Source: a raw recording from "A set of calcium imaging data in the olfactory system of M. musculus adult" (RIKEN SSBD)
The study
In vivo two-photon GCaMP imaging (Olympus FV1000) of the adult mouse olfactory system, from sensory neurons to mitral/tufted (M/T) cells, comparing activity during nasal airflow and during odors at several dilutions.

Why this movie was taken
It is one trial of a concentration series that includes acetophenone, guaiacol and blank (no odor) trials. The mouse is tracheotomized, with artificial sniffing, one cycle per 0.6 s (inferred). GCaMP3 (brighter when calcium rises) is in M/T cells of the olfactory bulb; that these are dendrites in glomeruli is inferred. Odor: acetophenone 1:900 (read from the file label). Stimulus times are not recorded; onset at about 55 s is inferred from signals in sampled trials of the series. Both panels show the same 453 x 24 µm strip. Top: fluorescence, gray. Bottom: dF/F against the mean of 48-53 s: black no change, red +30%, yellow +80%, white +150% or more, blue -25%, cyan -50%; 4 µm blur, detector offset not subtracted. 214 frames, 0.103 s apart, each the mean of 3 scans, cover 48.0-69.9 s of a 73 s recording. No motion or bleaching correction; no breathing trace.

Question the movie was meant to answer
Does M/T cell calcium change around odor delivery at this dilution, and if so where along the strip, when and in which direction?

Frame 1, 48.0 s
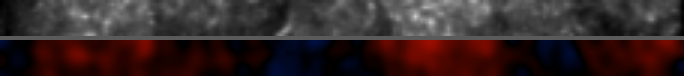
Mitral and tufted (M/T) cells are the output neurons of the olfactory bulb. Each typically sends one apical dendrite into a glomerulus, where sensory axons, usually sharing one receptor type, excite it with glutamate while periglomerular and other interneurons shape its firing. The mottled domains separated by darker gaps, each about 45–85 µm long, are probably neighbouring glomeruli filled with GCaMP3-bearing dendritic tufts, so the strip may sample several receptor channels at once.

Artificial sniffing draws air through the nose about every 0.6 s. In other work, sensory neurons respond to airflow pressure as well as odorants [PMC8007577], so M/T calcium can cycle without odor. The trial asks whether dilute acetophenone adds excitation, suppression or altered timing to that rhythm, and in which glomeruli.

The network is already uneven about 7 s before the inferred odor onset. M/T calcium is roughly 10–15% above its 48–53 s mean in a domain just past mid-strip, about 8% above in a broad domain toward one end and in another at the opposite end, and at or slightly below its mean in stretches between them. These dendrites may be near the peak of a sniff-driven cycle, but spontaneous activity or slight tissue movement could look the same in one frame; repetition at 0.6 s would favour airflow.

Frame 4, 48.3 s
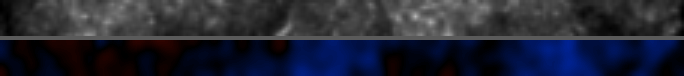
M/T dendritic calcium falls across most of the strip during these 0.3 s, half of one inferred sniff cycle, but the domains do not fall together. The domain just past mid-strip drops from about 11% above its mean to near it within 0.1 s, reaches 8% below at 0.2 s and is already recovering by 48.3 s. Its mid-strip neighbour bottoms at about 10% below at the same moment, while the neighbour on the far side is still sinking, to 10% below, at 48.3 s. A domain on the other side of mid-strip instead rises, peaks about 0.1 s after the start at 8% above, and only then declines.

A staggered fall would suit glomeruli locked to different phases of airflow, as sensory drive wanes and interneuron inhibition perhaps helps end M/T firing. The speed is possible for calcium: GCaMP3 releases calcium with a half-time of about 0.13 s at body temperature in vitro [PMC4630588], and the steepest fall loses about half its height in 0.1 s. Pulsation or a focus shift could still contribute. No odor is expected yet, so this is baseline; a rebound near 48.6 s would support the sniff rhythm.

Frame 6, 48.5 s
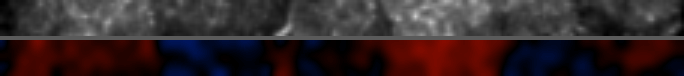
M/T dendritic calcium rebounds domain by domain, as a new sniff-driven volley would produce. The domain just past mid-strip climbs from about its mean to 13% above it within 0.1 s, then holds. The broad domain near one end rises more weakly alongside it, to about 6%. The mid-strip neighbour recovers from 8% below to baseline at the same time, while the neighbour on the far side stays low 0.1 s longer before recovering. The domain between mid-strip and the broad end domain instead slips to about 5% below its mean as others rise, then begins to recover.

The strongest rise stops at the gaps bordering its domain, as expected if glomeruli receive separate sensory input and follow airflow at different phases. GCaMP3 can brighten this quickly after a spike burst. The return roughly fits a 0.6 s rhythm, but one rebound cannot exclude breathing-locked focus shifts, although dendritic texture stays largely in place. This remains pre-odor baseline.

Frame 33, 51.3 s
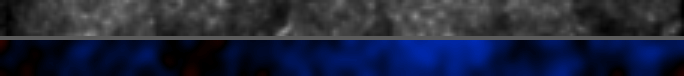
M/T dendrites keep cycling around baseline with every artificial sniff, each glomerular domain at its own time. The domain just past mid-strip peaks 12–14% above its mean at 49.1, 49.7 and 50.3 s and about 9% above at 50.9 s, with troughs of about 10–13% below between peaks. This is a clear 0.6 s rhythm, so the low point at 51.3 s is one phase of it, not a lasting decline.

The order repeats too. The broad end domain and the mid-strip neighbour rise and fall with the strongest domain. The domain beyond it follows about 0.1 s later, and the one between mid-strip and the broad end domain about 0.2 s later, a third of a cycle; it is therefore lowest, about 7% below, just as the centre peaks at 49.0 and 50.9 s.

Such phase offsets suit glomeruli with different airflow sensitivity, sensory delay or local inhibition. Dendritic texture dims and brightens with little sideways movement, and tracheotomy separates lung breathing from nasal flow, so airflow drive gains support, though a small rhythmic focus shift remains possible. No odor is expected yet.

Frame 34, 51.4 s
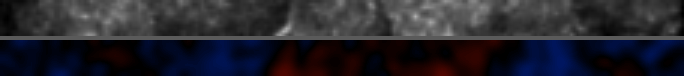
M/T dendrites in the two central domains begin another upswing, as a fresh sniff-driven volley would produce. Within 0.1 s, the domain just past mid-strip climbs from about 13% below its mean to 3% above, and its mid-strip neighbour from 8% below to 2% above. The two rise together, five 0.6 s cycles after the rebound near 48.5 s.

The flanking domains have not yet started to rise. The domain toward the broad end domain slips from its mean to about 5% below, as its later phase predicts, while the one beyond the strongest domain stays about 6% below, still waiting for its rise. The broad end domain recovers from 4% below almost to its mean.

Because neighbouring domains change by different amounts and at different times, a uniform brightness change fits poorly. Glomerulus-specific airflow timing, perhaps sharpened by inhibition between glomeruli, fits better, though a focus shift through uneven tissue remains possible. This is still pre-odor activity.

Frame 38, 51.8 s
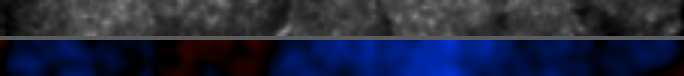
M/T dendrites in the central glomerular domains complete one swing of the sniff rhythm. The strongest domain and its mid-strip neighbour peak at 51.5 s, about 8–10% above their means. By 51.8 s the strongest has fallen to roughly 14% below and its neighbour to about 10% below. The trough at 51.2–51.3 s was some 0.5–0.6 s earlier, matching the 0.6 s cycle given 0.1 s sampling.

The domain toward the broad end domain again runs about 0.2 s late: it is 5% below its mean at the central peak, rises to about 4% above at 51.7 s as the centre falls, and is near its mean at 51.8 s. This repeated delay suits sensory drive or local inhibition arriving at a different sniff phase.

The central drop takes 0.3 s, roughly two GCaMP3 off half-times, so the end of a spike burst can account for it without a focus shift, although a small one cannot be excluded. No odor is expected yet; any later response must stand out from these swings.

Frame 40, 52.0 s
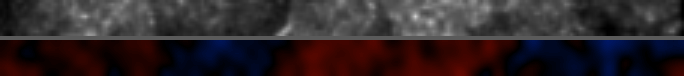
M/T dendrites in the central glomeruli begin the next upswing, which fits a new sniff volley of sensory input. The domain just past mid-strip climbs from 14% below its mean to about 7% above within 0.2 s, most of it in the last 0.1 s. Its mid-strip neighbour, already near baseline at 51.9 s, reaches a similar level. The previous peak, at 51.5 s, came one 0.6 s cycle before this one is due to crest.

The broad end domain joins the rise, going from about 4% below to 3% above. The domain between it and mid-strip falls from slightly raised to about 3% below, keeping its delayed phase, while the one beyond the strongest stays slightly low and lags.

The mid-strip neighbour is a step ahead on this rise, although over the baseline the two central domains peak together on average. The later flanks are the more reliable offset. Rhythmic focus shift remains possible, and this is still pre-odor activity.

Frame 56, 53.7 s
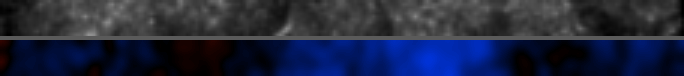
M/T dendrites continue their sniff-linked swings, and the strongest domain just past mid-strip ends in its lowest trough so far, though only just. It peaks 6–8% above its mean at 52.1, 52.6 and 53.2 s and dips 14–17% below at 52.4, 53.0 and 53.7 s, one full swing every 0.6 s. Its mid-strip neighbour falls to about 11% below. The low endpoint is thus a sniff phase and not the start of odor suppression, although this domain's peaks have shrunk and its troughs deepened since 48 s, a slow downward drift of several percent.

The domain toward the broad end domain again follows about 0.2 s after the centre, reaching 9% above its mean at 52.3 s while the centre falls. The domain beyond the strongest peaks at 52.8 s, 0.1–0.2 s after it. These offsets suit glomerulus-specific airflow timing. Most domains sit low together at 52.5 s, however, so a shared airflow phase also contributes, and a small focus shift may.

The inferred odor onset is still over a second away; these troughs show how large pre-odor swings can be.

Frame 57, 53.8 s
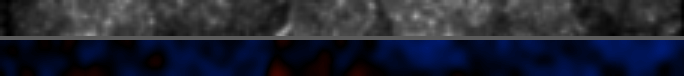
M/T dendrites in the central glomeruli are climbing out of the trough, so the low point at 53.7 s was a passing phase of the rhythm and not lasting suppression. Within 0.1 s the domain just past mid-strip recovers from about 17% below its mean to 5% below. Its mid-strip neighbour goes from 11% below to its mean, with small patches slightly above, so it is a step ahead again, as at 52.0 s.

The domain toward the broad end domain slips from its mean to about 4% below as the centre rises, keeping its delay of about 0.2 s. The domain at the opposite end, which runs about 0.1 s late, is at its own trough, 9% below.

A new airflow-driven volley that arrives first at the central glomeruli would explain this. Such recovery could also include tissue returning to focus, though changes in different directions argue against a uniform shift. The inferred odor onset is still about 1.2 s away.

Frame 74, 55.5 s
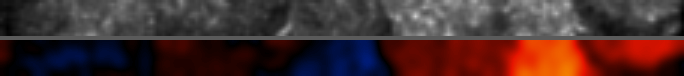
M/T dendrites in the domain beyond the previously strongest one now show the first rise that clearly exceeds the sniff rhythm, probably the start of an acetophenone response. Until 55.4 s the glomeruli keep swinging around baseline, although the sniff peak at 55.1 s is the largest so far in the mid-strip neighbour (16%) and the broad end domain (12%). Then, within a single 0.1 s step, the responding domain jumps from near its mean to about 40% above, over 50% in places, and the opposite end domain from its mean to about 23%. Nothing comparable happens there at this time in the series' blank trial.

The domain just past mid-strip rises too, to 13%. That is within its usual range, but its normally synchronous mid-strip neighbour falls to 6% below, so the strip's usual timing has been broken. In the blank trial this same domain is strongly excited from 55.4 s, so it may be responding to the delivery switch itself.

The steep edge of the strongest rise suits odor-driven sensory glutamate exciting a particular glomerulus more than a focus shift. Timing fits the inferred onset, though that was itself estimated from such signals; persistence over later sniffs would strengthen the case.

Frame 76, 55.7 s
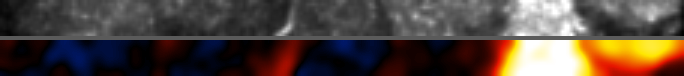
M/T dendrites in the domain beyond the previously strongest one are now strongly excited, far beyond any pre-odor sniff swing. Their calcium climbs from about 40% above the mean to about 105% at 55.6 s and reaches the 150% top of the scale at 55.7 s. The opposite end domain rises with them but less, from about 23% to 75%, and the weaker rise in the dark gap between them could be scattered or blurred light.

The domain just past mid-strip instead falls from 13% above to near its mean. Its mid-strip neighbour stays about 3% below when its next sniff peak is due. This steep, glomerulus-restricted rise argues firmly against a focus shift. Acetophenone probably activates receptors feeding these two glomeruli, whose sensory axons release glutamate and drive M/T bursts, with one channel more sensitive or more strongly amplified. The missed peak and the drop next door could be lateral inhibition or weaker sensory drive, but one cycle is not enough to tell.

A thin process on the far border of the mid-strip neighbour brightens by about 15% without that domain rising. It may have its own input, though so far the rise is no larger than its pre-odor swings.

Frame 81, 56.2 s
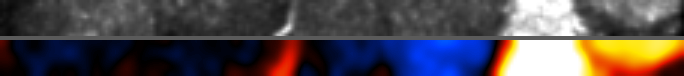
M/T dendrites in the domain just past mid-strip now lose calcium steadily while their strongly excited neighbour stays at about 150% or more above its mean, so acetophenone may be suppressing one glomerulus as it excites another. The fall runs from near the mean at 55.7 s to 10% below at 55.9 s and about 20% below at 56.2 s. It deepens in every frame for 0.5 s, without the rebound seen in pre-odor cycles, whereas the same domain is excited at this time in the blank trial.

This slide suits GCaMP3 decay after M/T firing drops, through interneurons recruited by excited glomeruli or through weaker sensory drive. In other work, suppressed M/T calcium nearly always came with suppressed glutamate input [PMC8059884], so the second is a serious candidate. Light spilling from the neighbour would brighten this domain, not dim it. The depth only slightly exceeds the 53.7 s trough, so the next sniffs must confirm it.

The opposite end domain eases from about 75% to 53% and recovers to 80%, as if each sniff renews its excitation. The thin process beside the mid-strip neighbour climbs past its pre-odor range, to about 24%, while that domain stays slightly low: probably a separate odor-responsive dendrite.

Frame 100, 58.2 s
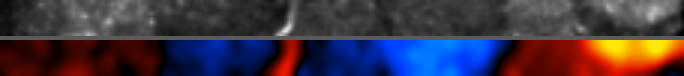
M/T dendrites in the most strongly excited glomerulus are ending their burst while the opposite end domain stays active, so the two excited channels differ in duration as well as strength. The first stays near or above the top of the scale until about 56.9 s, then falls to about 90–100% at 57.1–57.4 s, 55% at 57.7 s, 28% at 57.9 s and 13% at 58.2 s. The end domain swings between about 45% and 80% every 0.6 s, as expected if each sniff renews its drive. Its persistence suggests that odor is still acting, so the decline next door probably reflects adapting sensory input or growing inhibition; adapting glutamate signals are known in such glomeruli [PMC8059884].

The domain just past mid-strip fails to rebound for over three sniff cycles, settling about 29% below its mean with its swing almost abolished, which supports real suppression. Because this outlasts its neighbour's strong excitation, that glomerulus is unlikely to be its only moment-to-moment source.

Weaker suppression is broader: the mid-strip neighbour sits about 10% below with a reduced swing, and the domain beyond it about 7% below with its swing nearly gone. The thin process between them keeps pulsing 10–30% above its mean, so they do not all share one input.

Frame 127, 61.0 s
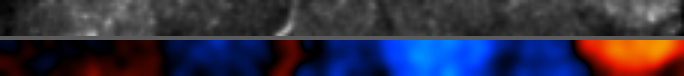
M/T dendrites in the formerly strongest glomerulus have gone from excitation to mild suppression, while the opposite end domain remains active. Calcium in the first reaches baseline at 58.7 s and 10% below by 59.0 s, then settles 10–14% below. Adaptation alone would bring it back to baseline, so the undershoot suggests inhibition, loss of its baseline airflow drive, or an after-hyperpolarization; bleaching is unlikely to explain it, since the blank trial averages only about 3% below in this domain at these times.

The end domain's sniff peaks ease from about 78% to 62–65% and its troughs from 45% to about 30%, so its drive is weakening but still pulsed.

In the domain just past mid-strip, M/T calcium stays about 30% below its mean and its sniff swings are nearly gone, as if airflow no longer drives it effectively. The domain between mid-strip and the broad end domain is similarly flat at 6–10% below. The mid-strip neighbour still swings and just reaches baseline at 60.5 s. The broad end domain, in contrast, now pulses from its mean to about 10% above, and the thin process keeps pulsing. Suppression is therefore glomerulus-specific and not general bleaching or defocus.

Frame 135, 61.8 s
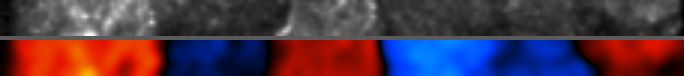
M/T dendrites in the broad end domain now become strongly active about 6 s after the first odor response, while the long-active opposite end domain loses its excitation. In the broad domain, whose sniff pulses had been near 10%, calcium reaches about 17% at 61.3 s, falls to 8% at 61.5 s, then climbs steeply to about 37% at 61.8 s, nearly 50% along individual processes. The two peaks about 0.5 s apart suit sniff-timed volleys, and the second exceeds every earlier swing of this domain.

The opposite end domain falls from a sniff peak of 58% to 16% at 61.5 s, then recovers to only about 29%. Its loss of drive and the broad domain's surge together suggest that odor has just ended. Other trials support this: with guaiacol the broad domain gains an extra surge at 61.6–61.8 s, as if delivery switched then. Rebound as inhibition lifts, or a response to the switch, is probable; delayed odor excitation may add to it.

The mid-strip neighbour joins the second rise, going from slight suppression to about 20% above. The domain between these two stays 7% below, the one just past mid-strip about 30% below and the next one 14% below, so any release is selective, not bulb-wide.

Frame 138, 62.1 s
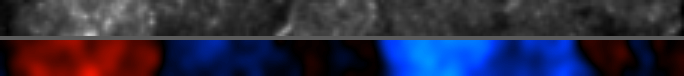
M/T dendrites in the broad end domain and its mid-strip partner lose calcium between sniff-driven volleys, while the opposite end domain loses the last of its odor excitation. Over 0.3 s, about half a cycle, the broad domain falls step by step from about 37% above its mean to 15%. The mid-strip neighbour goes from 20% to baseline, and the opposite end domain from about 22% to baseline. A fall over this time suits GCaMP3 decay after a spike burst, with sensory drive waning and interneurons probably helping to stop firing.

The domain just past mid-strip stays about 31% below its mean, the one beyond it about 16% below, and the one between the two active domains about 7% below, so a general dimming or focus shift explains this poorly. Those glomeruli appear uncoupled from the sniff swing, consistent with continuing suppression.

The broad domain's late activity is therefore pulsed, but whether it is post-odor rebound or delayed excitation remains open. A new rise near 62.3–62.4 s would show that sniffing keeps driving it.

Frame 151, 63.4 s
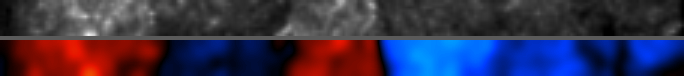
M/T dendrites in the broad end domain and mid-strip neighbour are driven again by successive sniffs. Calcium in the broad domain peaks at about 24% above its mean at 62.3 and 63.0 s, dropping to 7–8% between volleys, and is climbing again at 63.4 s. The neighbour grows from 19% to 28% at the same two peaks, well above its pre-odor swings. The 0.6–0.7 s spacing fits airflow-timed volleys, and falls of 0.3 s are within reach of GCaMP3.

The opposite end domain goes the other way, from near its mean to 16% below, with almost no pulsing. Its excitation has ended in an undershoot, as in the first strongly excited glomerulus, which is now about 20% below. The domain just past mid-strip stays about 33% low. The domain between the two active ones, flat and suppressed until 62.4 s, briefly returns to its mean at 63.1 s, about 0.2 s after their peak, so its delayed sniff rhythm is coming back.

Odor-excited glomeruli are thus now quiet while others answer sniffs strongly. This suits post-odor rebound, perhaps through released inhibition, but without a recorded offset delayed excitation remains possible.

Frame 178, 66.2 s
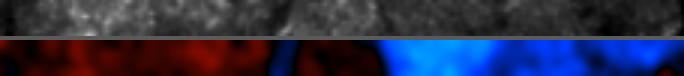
M/T dendrites in the broad end domain and mid-strip neighbour keep following every sniff after the presumed odor offset. The broad domain peaks 18–25% above its mean each 0.6 s until 65.4 s and about 16% at 66.0 s, returning to within 2–7% of baseline between volleys. The neighbour peaks near 30% until 65.4 s, then at about 19%. The low values at 66.2 s are the trough of a cycle. Both domains pulse more strongly than before odor, as if their airflow drive were enhanced or released from inhibition; the blank trial shows no such increase.

The domain between these two is recovering from its odor-period suppression. Its sniff peaks climb from near 1–5% to about 10% above its mean at 65.6 and 66.2 s, again about 0.2 s after the others, so its characteristic delay has survived the odor.

The domain just past mid-strip stays 33–35% low, and the two formerly excited glomeruli about 20% low, with little pulsing. In the blank trial the first keeps swinging and averages only about 9% low, and the others 3–5% low, so bleaching or routine drift cannot account for these levels. Prolonged inhibition or weakened sensory drive is probable.

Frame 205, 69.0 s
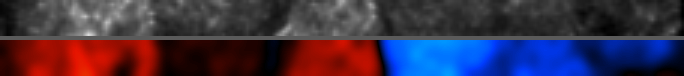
M/T dendrites in the broad end domain and the mid-strip neighbour are still driven strongly by airflow. The broad domain peaks at 24% above its mean at 66.5 s, about 14–16% over the next three sniffs and 21% at 69.0 s, with returns to near baseline between them. The neighbour peaks steadily at 20–24%. Seven or more seconds after the presumed offset, the pulses of both remain larger than before odor.

The domain between them has become more active still, its sniff peaks reaching 11% at 66.7 s, 18% at 67.3 s and 13–16% at 67.9–68.6 s, above its pre-odor range. It again peaks about 0.2 s after both, which suits a glomerulus-specific airflow delay or local inhibition. Its earlier suppression is therefore reversible.

The domain just past mid-strip stays about 33% low, almost without pulsing, and the first excited glomerulus about 20% low. The end glomerulus begins to recover, from 22% to about 13% below. Because active domains keep returning to baseline or above, general bleaching cannot explain the suppressed ones; lasting inhibition or weakened sensory drive is probable, though some local focus drift remains possible.

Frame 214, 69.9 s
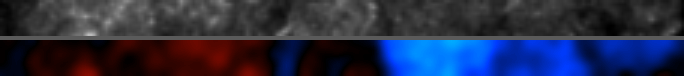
M/T dendrites in the three still-responsive glomeruli complete one clear sniff cycle as the movie ends. Calcium in the broad end domain peaks about 20% above its mean at 69.0 and 69.6 s, as does the mid-strip neighbour, and both return to near baseline between and after. This 0.6 s interval directly matches the inferred airflow rhythm. The domain between them peaks at about 13–14% at 69.2 and 69.8 s, a lag of roughly 0.2 s, perhaps from later sensory drive or early inhibition.

M/T calcium in the domain just past mid-strip stays about 34% low and in the first excited glomerulus 20% low, both without clear pulsing, some 14 s after the inferred onset. The end glomerulus is still 7–17% low but swings with the sniff again, so its airflow drive is returning.

In the blank trial the domain just past mid-strip is excited when odor would start and still swings with every sniff at this time, about 9% low. Its lasting silence here therefore follows the acetophenone trial and is not ordinary drift. The trial shows glomerulus-specific excitation, prolonged suppression and late, sniff-paced activity; whether the silence comes from inhibition or from reduced sensory glutamate is not measured.

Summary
Mitral/tufted (M/T) cells carry the olfactory bulb's output. Their dendrites are excited by sensory axons in glomeruli and restrained by interneurons. GCaMP3 reports their calcium across about six probable glomeruli.

From 48 to 55 s, M/T calcium swings around baseline every 0.60 s in all domains, by up to about 15% in the strongest, with fixed timing differences of 0.1–0.2 s. At 55.5–55.7 s, one domain jumps to the 150% top of the scale and the adjacent end domain to about 75%. The first falls to 13% by 58.2 s, then below baseline; the second pulses with each sniff until about 61.5 s. A thin process near mid-strip also brightens and pulses, by 10–30%, through the same period. The domain just past mid-strip sinks from 55.8 s to about 30% below its mean and stays there, almost without pulsing. Its mid-strip neighbour and the next domain are more weakly suppressed, by 7–10%, and recover. From about 61.5 s the broad end domain and the mid-strip neighbour become strongly active and follow sniffs until 69.9 s. Glutamate drive, adaptation and inhibition probably shape these responses, but none was measured.

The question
Yes for this trial: M/T calcium changes around the inferred odor onset, in opposite directions in different glomeruli. Excitation is the strongest evidence: two neighbouring domains toward one end rise at 55.5–55.7 s, far beyond pre-odor swings (compare 51.8 and 55.7 s), and neither does so in the blank trial. Suppression just past mid-strip is clear by 56.2–58.2 s and lasts to 69.9 s. In the blank the same domain is instead excited from 55.4 s and later keeps its sniff rhythm, so its silence here is not ordinary drift. Acetophenone 1:100 repeats the excitation and suppression, and excites the broad end domain and thin process more; two guaiacol dilutions give other patterns. The late rise at 61.8 s coincides with the end of the end domain's excitation and with changes in the guaiacol trials, so odor probably stops near 61.5 s. Remaining limits: stimulus times are not recorded, each condition was seen once, and the blank's excitation shows that delivery itself, or a residual odor, drives one glomerulus.

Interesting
1. The domain between the broad end domain and mid-strip peaks about 0.2 s after its neighbours, before odor in all five trials compared and again after odor here. Confident of the lag, not its cause: delayed sensory drive or early inhibition. Test: record airflow, image sensory axons, vary sniff rate and block inhibition.

2. The domain just past mid-strip swings most before odor, then loses both calcium and rhythm for some 14 s. In other work suppressed M/T calcium usually accompanied suppressed glutamate input [PMC8059884], so receptor-level or presynaptic silencing rivals lateral inhibition. Confident of the suppression, unsure of its cause. Test: image glutamate or axon terminals in the same glomerulus, and block GABA receptors.

3. The broad end domain pulses weakly late in the odor, surges at 61.8 s, and then, like the mid-strip neighbour, answers each sniff more strongly than before odor. Rebound from inhibition, a response to the switch, or delayed weak excitation (it is excited during 1:100) could each contribute. Low confidence in mechanism. Test: record odor offset, vary odor duration, and stop airflow after odor.

